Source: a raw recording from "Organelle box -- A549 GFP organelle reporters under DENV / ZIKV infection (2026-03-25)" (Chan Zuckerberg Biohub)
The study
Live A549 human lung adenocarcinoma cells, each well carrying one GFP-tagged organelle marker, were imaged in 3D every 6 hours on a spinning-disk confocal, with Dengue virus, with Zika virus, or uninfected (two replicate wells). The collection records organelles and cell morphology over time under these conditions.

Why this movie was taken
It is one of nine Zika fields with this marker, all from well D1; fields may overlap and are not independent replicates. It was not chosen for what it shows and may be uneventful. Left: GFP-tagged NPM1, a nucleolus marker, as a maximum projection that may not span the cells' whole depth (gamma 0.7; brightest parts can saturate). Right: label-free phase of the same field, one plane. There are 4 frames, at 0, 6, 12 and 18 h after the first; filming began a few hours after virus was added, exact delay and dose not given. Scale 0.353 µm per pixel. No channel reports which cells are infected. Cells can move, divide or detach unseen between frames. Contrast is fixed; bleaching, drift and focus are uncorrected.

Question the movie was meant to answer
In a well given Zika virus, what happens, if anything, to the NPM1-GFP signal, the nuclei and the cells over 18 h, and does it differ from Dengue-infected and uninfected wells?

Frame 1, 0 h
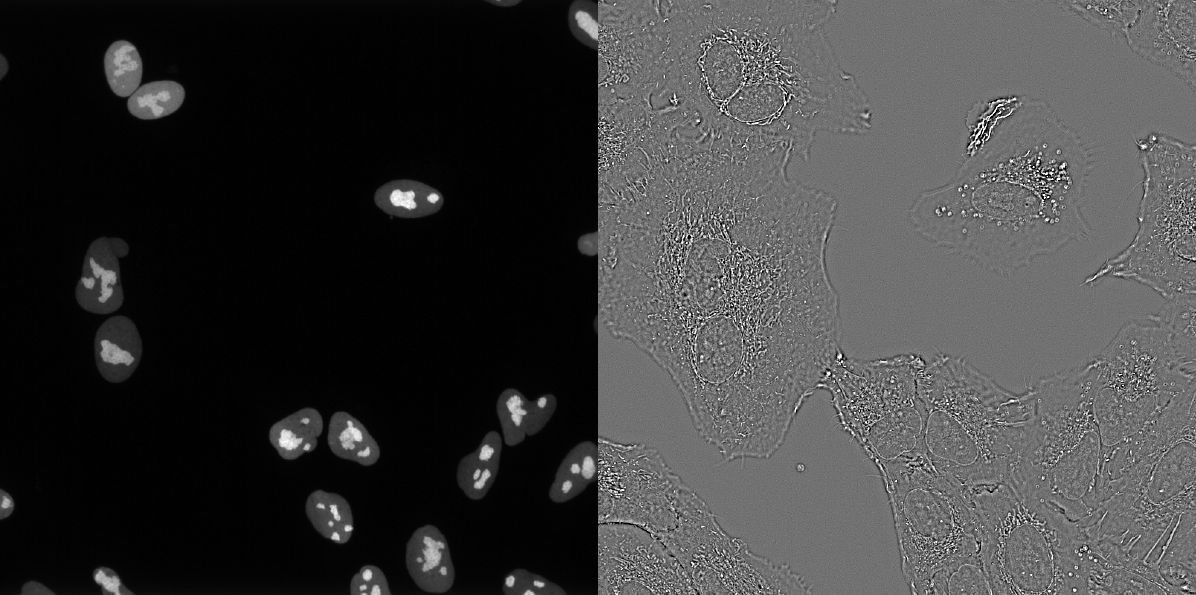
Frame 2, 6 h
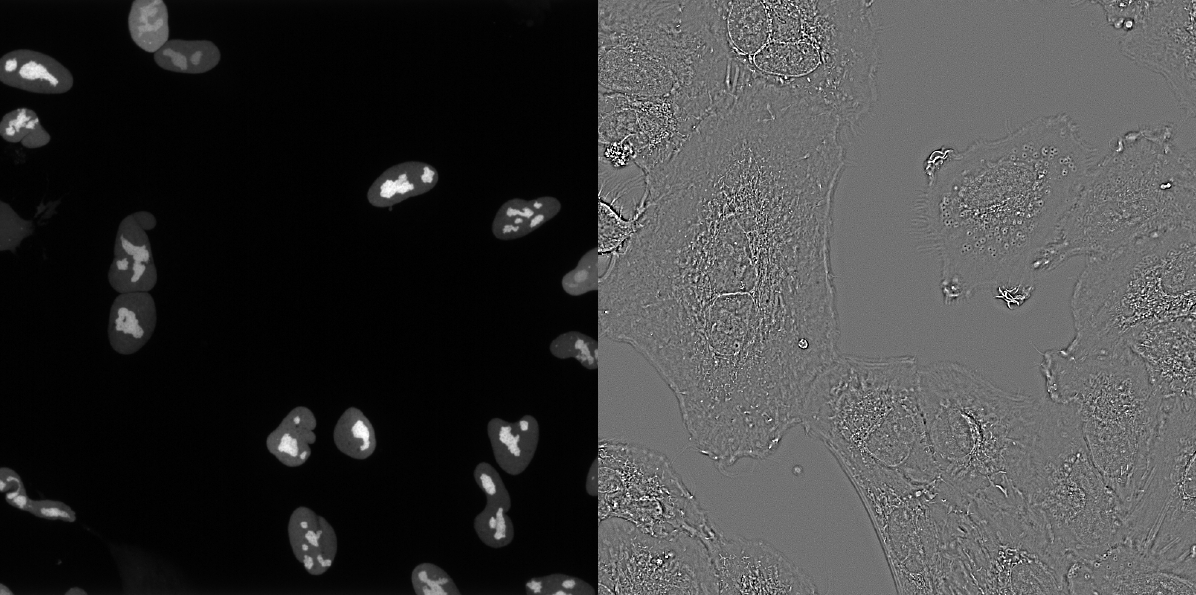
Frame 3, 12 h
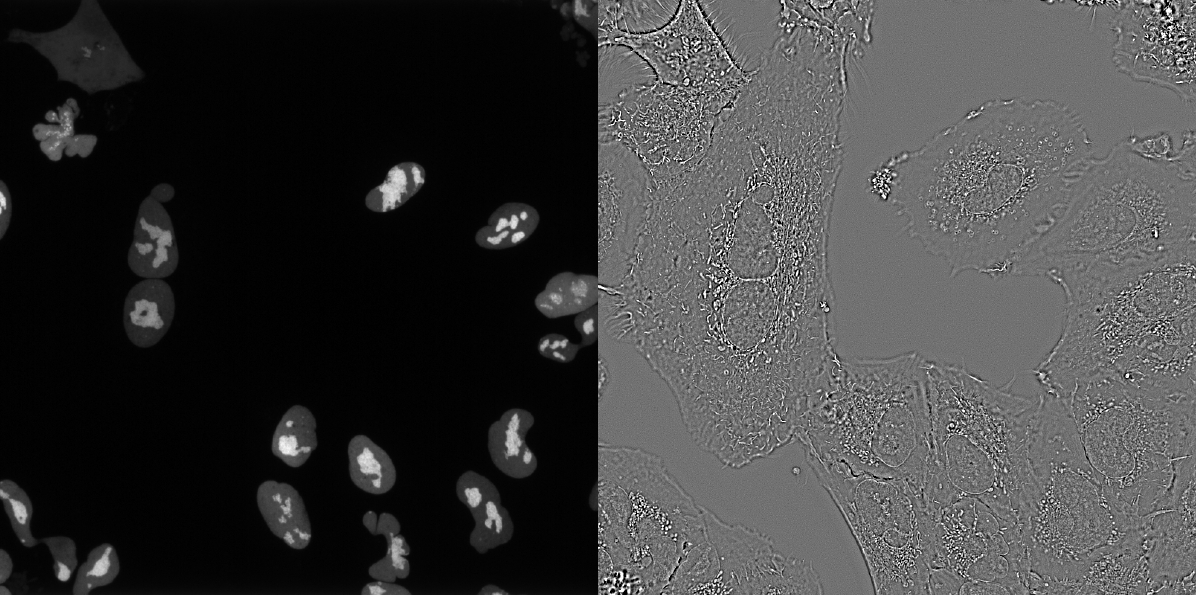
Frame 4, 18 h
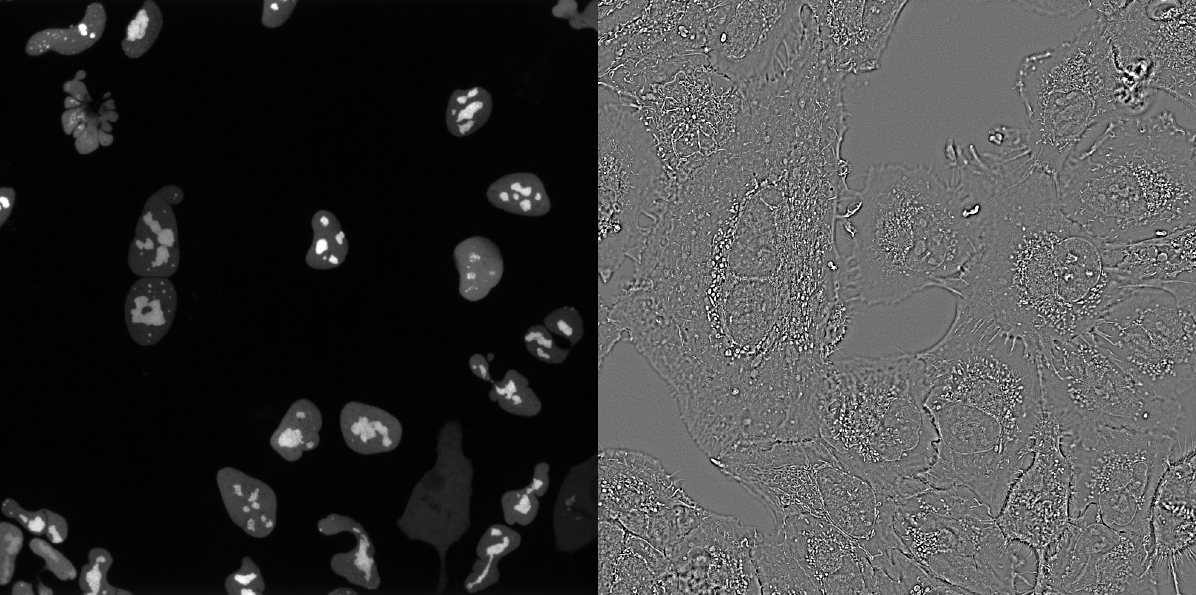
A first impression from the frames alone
Nuclear lobing becomes common while most nucleoli stay solid. Seen: mostly oval or mildly notched nuclei at 0 and 6 h; by 12 and 18 h many are hooked, fingered, bilobed or bridged, yet most hold bright compact NPM1 bodies. The earlier notes scored about 1 in 11 strongly indented at the start and 35-50% at 18 h, with a similar rise in a second Zika field and 10% or less at the end in uninfected fields. Inference: something acts on nuclear shape (lamina, cytoskeleton, juxtanuclear membranes or missegregation) without disrupting the granular component. Crowding rises as the sheet fills and could contribute, so density must be matched. One well per virus limits the claim.

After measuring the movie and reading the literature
Nuclei bend and lobe in Zika-exposed cells
In three fields of one Zika-exposed well, 34 of 64 nuclei were bent, lobed or fingered at 18 h against 5 of 29 in two uninfected fields, with nucleoli mostly bright and compact; bean-shaped nuclei are already described for Zika, infection was not marked here, and Dengue at similar crowding looked much the same.

No stain marks infection, the lamina or the viral compartment, there is one Zika well, and my one test of mechanism (phase texture in nuclear concavities) came out against it. What follows is a shape change, with its cause inferred.

In three fields of the Zika-exposed well, nuclei change shape over 18 h. At the start most are oval or mildly notched; by the end many are hooked, bilobed, fingered or bridged. Scoring shuffled crops, I called 7 of 38 strongly lobed at 0 h and 34 of 64 at 18 h, against 2 of 21 and 5 of 29 in two uninfected fields. Solidity gave 7/38 to 36/64 and 2/21 to 2/29. The main field went from 2/11 to 8/19; ZIKV_4 rose least convincingly.

Crowding rises too. At medium density, Zika low-solidity nuclei climb 11, 29, 41, 55% while uninfected ones stay at 8-17%. Density-stratified odds ratios are 14 by solidity and 4 by eye. Yet the sparsest stratum shows no difference by eye (2/9 each), and the densest holds 23 of the 34 lobed Zika nuclei with only 6 controls. Crowding is thus not the whole story but is incompletely controlled. Dengue at similar density was 43% by eye against Zika's 48%, so nothing specific to Zika is claimed.

The movies are maximum projections: overlapping or tilted nuclei might look lobed. Isolated nuclei keep the effect by solidity (18/36 vs 2/24) and only borderline by eye (15/36 vs 4/24, p=0.05). Nuclear height is not available.

Nucleoli mostly stay solid: NPM1 contrast is the same in 34 lobed and 30 unlobed Zika nuclei, within the limits of saturation. One rosette-shaped nucleus with dispersed NPM1 is an exception.

The likely cause is known. In the nearest paper opened, PMC8699624, the nucleus is typically distorted into a bean-like shape beside the Zika replication compartment, which is mature in 23% of infected cells at 12 h and 79% at 24 h. PMC7354628 recounts kidney-shaped nuclei with viral NS3 at the concave face. Some phase images fit, but uninfected cells also have granule clusters by their nuclei. Faulty nuclear reassembly after division could explain bridges and dumbbells, and six-hour sampling cannot test it.

What is left as new is modest: a live A549 series, more complex lobing than a single dent, and preserved nucleolar contrast. Antigen and lamin staining in replicate wells, with faster imaging, would decide.

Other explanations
1. Crowding alone, about 12%. For: Zika fields fill most, 23 of 34 lobed Zika nuclei are in the >7 stratum, where there are only 6 uninfected nuclei, and the <=4 stratum shows no difference by eye. Against: density-stratified odds ratio 14 (solidity, p=2e-4) or 4 (eye, p=0.02); at density 3.5-8, Zika 55% (n=29) vs uninfected 10% (n=21) by solidity and 48% vs 19% by eye; within Zika at 18 h solidity hardly follows density (rho -0.17, p=0.18).
2. Faulty nuclear reassembly or missegregation as main cause, about 15%; may contribute. For: dumbbells, bridges and fragments. Against: mitoses also occur in uninfected2_8 with little lobing. Six-hour gaps prevent lineage tracking, so untested.
3. Well or reporter-clone difference unrelated to virus, about 10%. For: one Zika well; lobed nuclei exist in uninfected fields and 4/14 in ZIKV_4 at the start. Against: no significant difference at 0 h, steady rise later, both control wells flat.
4. Segmentation, projection or my removal of crops, about 3% as the whole cause. Against: eye and solidity agree (AUC 0.92), uncurated counts show the same rise, isolated nuclei keep the solidity result. For: isolated nuclei by eye are borderline (p=0.05).

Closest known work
Nearest: PMC8699624 (passages opened), Zika viroplasm and microtubule-organising centres. Same: nucleus typically distorted into a concave bean-like shape beside the viroplasm, which matures between 12 and 24 h; the text cites Figure 1 and Movie S1, so those probably show it. Differs: immunofluorescence with infection markers, SNB19 cells for at least part; no multi-lobed fraction or nucleolar readout in the passages read. What is left as new: a live A549 series, more complex lobing than one dent, preserved NPM1 contrast.
PMC7354628 (passages opened): recounts earlier reports that Zika-infected nuclei become kidney-shaped with NS3 at the concave face, and that NS3 associates with lamin with extrusion sites; its own data show nuclear-envelope changes for Zika and Dengue. Differs: no live time course or NPM1 contrast in those passages.
PMC13288479 (word search only, no match): abstract reports Zika replication vesicles clustered on one side of the nucleus in A549 and other cells.
PMC10766649 (word search): SUN2 and cytoskeleton in flavivirus replication; no nuclear-shape passage found.
PMC13517270 (word search, no match): NS3-driven compartment beside the nucleus.
PMC11103583 and PMC11796389 (abstracts only): ANKLE2 dysfunction and abnormal nuclear morphology; Zika NS4A binds ANKLE2. Leads for rival 2.
PMC5180086 (abstract only): Zika causes mitotic abnormalities in neural progenitors.

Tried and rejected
Results against my reading:
- Phase texture inside concavities: no excess in Zika (0.96, n=48, vs 1.06, n=7).
- Sparsest stratum, by eye: Zika 2/9, uninfected 2/9.
- Dengue at density 3.5-8: 43% by eye and by solidity (n=14), near Zika's 48% and 55% (n=29); over all densities Zika vs Dengue p=0.15 (eye), 0.03 (solidity). One Dengue field.
- Isolated nuclei, by eye: 15/36 vs 4/24, p=0.05.
- Logistic model with density, cells resampled within each field and frame: Zika-by-time coefficient 0.81, interval -4.15 to 2.72, so it does not exclude zero; zero-count groups make the fits unstable.
- Uninfected by eye 17% at 18 h, above the first reader's 10%.
- Per-field median solidity of ZIKV_4 hardly changes (0.940 to 0.938, uncurated).
Method rejects: a first fixed threshold missed dim nuclei; replaced by a per-nucleus threshold.
A folder other9 was in the sandbox although I had not opened it; provenance unclear and my five movies used, so not measured. One attempt to view it failed.

